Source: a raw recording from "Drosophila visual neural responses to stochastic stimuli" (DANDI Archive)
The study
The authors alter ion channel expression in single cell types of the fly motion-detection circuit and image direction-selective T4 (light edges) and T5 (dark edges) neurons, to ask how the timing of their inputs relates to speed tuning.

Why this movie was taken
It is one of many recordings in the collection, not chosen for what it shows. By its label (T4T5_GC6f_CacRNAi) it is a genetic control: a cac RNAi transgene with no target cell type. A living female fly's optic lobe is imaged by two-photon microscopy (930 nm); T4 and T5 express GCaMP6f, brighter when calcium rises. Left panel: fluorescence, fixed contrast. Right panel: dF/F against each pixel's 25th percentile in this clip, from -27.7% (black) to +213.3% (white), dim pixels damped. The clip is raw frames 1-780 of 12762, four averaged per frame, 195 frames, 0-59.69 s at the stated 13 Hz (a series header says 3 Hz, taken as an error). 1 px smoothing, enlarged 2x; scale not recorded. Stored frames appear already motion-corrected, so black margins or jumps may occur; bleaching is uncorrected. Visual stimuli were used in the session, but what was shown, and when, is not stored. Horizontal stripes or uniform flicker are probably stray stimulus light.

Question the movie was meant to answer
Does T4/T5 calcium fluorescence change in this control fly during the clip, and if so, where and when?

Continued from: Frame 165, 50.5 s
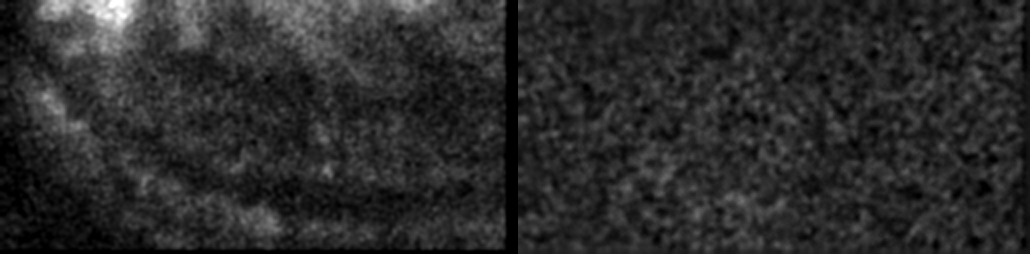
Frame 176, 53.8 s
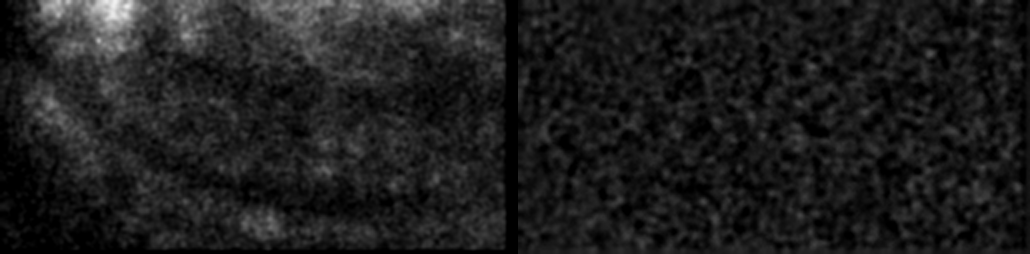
The T4/T5 neurons settle fully to rest after the fourth wave, and no group of arbors is driven again through 53.8 s. A faint, patchy lift along the outer curved band is just discernible at 50.5 to 51.1 s and gone by 51.7 s. It is probably the last calcium being cleared, with GCaMP6f dimming behind it, although it is barely above noise.

The larger change is the end of the diffuse darkening that began near 48 s. It runs from about 10% at 50.5 s to baseline by 51.7 s, across bands and the darker strips between them, and then drifts only a few percent lower. Calcium leaving particular arbors should dim those most, so less stray light, as during the earlier fall from 20.3 s to about 27 s, fits better; slight bleaching or focus change could explain the small later drift. The fall as a whole accompanied the fourth wave, as the earlier fall accompanied the second, but its last part finds no visible arbors responding, as if any dark edge had already left their view.

Inner processes far from the bright clumps remain quiet over four seconds after the wave, further weakening any fixed link to it.

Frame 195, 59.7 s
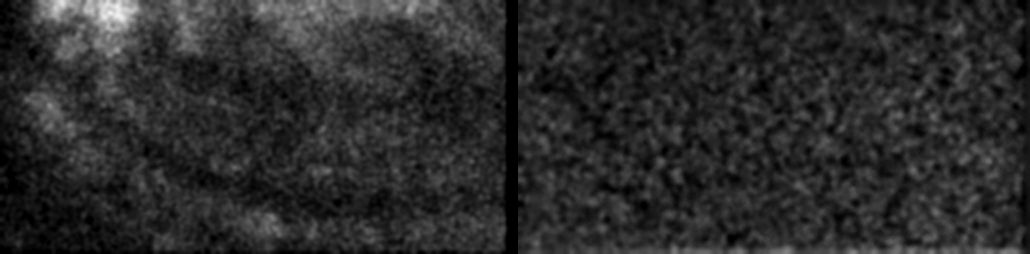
The T4/T5 neurons stay at rest to the end of the clip, with no wave or local rise after the fourth wave. Through 58.8 s the dF/F map holds only shifting grain, and the outer curved band and bright clumps keep their resting appearance.

From 59.1 to 59.7 s dF/F lifts across the field, by about 12% over the last three frames, and the empty area outside the bands brightens with it. As near 8.6 s and 33 s, a rise that ignores arbor borders fits added stray light from a brighter display, here a third one about 25 s after the second. Local calcium rises followed the first lift by about 2.5 s; any response to this one would fall outside the clip.

In answer to the question, this control fly's T4/T5 calcium does change: four brief waves pass along the outer band, starting near 11, 23, 33 and 48 s, with inner arbors joining most of them clearly and others at the far side firing separately from about 35 to 43 s. The first and third waves ran while the stray light was climbing and the second and fourth while it was falling, which fits light and dark edges sweeping in each direction. Each ends in rest, consistent with transient visual drive, but without the stimulus record direction selectivity cannot be tested.

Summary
T4 and T5 neurons compare light-edge and dark-edge signals from neighbouring points in visual space. In other work, motion in a preferred direction depolarizes them, calcium enters, and GCaMP6f brightens. Here the arbors were mostly at rest, with brief, local calcium rises. Waves crossed the outer curved band at about 11.1-12.6 s and 23.1-24.3 s, moving away from the bright clumps, and at 33.2-35.7 s and 47.7-49.8 s, moving toward them. Each group handed over to its neighbour and recovered quickly, probably as an edge crossed successive columns. Inner arbors joined the second, third and fourth waves clearly; in the first there was only one brief spot at its end. Arbors at the side far from the clumps, including the far end of the outer band, also fired from about 34.8 s and more strongly from 37.2 s; activity then passed to deeper arbors, which peaked at 39.7 s and were near rest by 43 s. A diffuse light, added equally to empty tissue and arbors, rose at 8.6-12.3 s, held near 40%, fell at 20.3-27 s, rose again at 33-38 s, fell at 48-51.7 s, and began a third rise at 59.1 s. It is stray display light, not calcium.

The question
Yes, T4/T5 calcium fluorescence changes in this control fly. The movie answers where and when clearly within this field, and gives good indirect evidence on the cause. Sequences at 11.1-12.6, 23.1-24.3, 33.2-35.7 and 47.7-49.8 s show travel; the 0.0 and 57.8 s frames show rest. The first and third waves fall within light rises and the second and fourth within light falls, and the arbors are silent on the steady plateaus apart from the far-side tail to about 43 s. Three other control flies in the collection show light rises and falls at nearly the same times, with local responses clustered around them, so a shared visual stimulus, probably light and then dark edges, very likely drives the waves. Which pattern was shown is still not stored. Direction selectivity, T4 versus T5 identity and any effect of the untargeted RNAi cannot be judged. Absolute speeds depend on the assumed 13 Hz.

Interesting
First, the outer band carried waves in both directions, during both rising and falling light. It may contain intermingled arbors with different preferences, for example T4 and T5 terminals, which share lobula plate layers in other work (PMC7655108), or dendrites before the axons sort into layers. I am confident of both directions, but not of the explanation. Moving edges in known directions, with subtype-specific drivers and an anatomical stack, would test this.

Second, an inner spot near the clumps rose by about 65-70% in the second and fourth waves, which run in opposite directions during falling light, and not in the first or third. It may belong to dark-edge (T5) arbors of mixed direction preference. The pattern is secure, though from two events of each kind; the identity is a guess. Light and dark edges shown separately would test it.

Third, far-side arbors fired in two steps from about 34.8 s, the second step matching a second rise in stray light at 36.9-38.2 s, and activity then passed to deeper arbors. They may view a different part of the screen or prefer a different direction. The sequence is secure, its cause unknown. Receptive-field mapping and recordings in darkness would separate these.

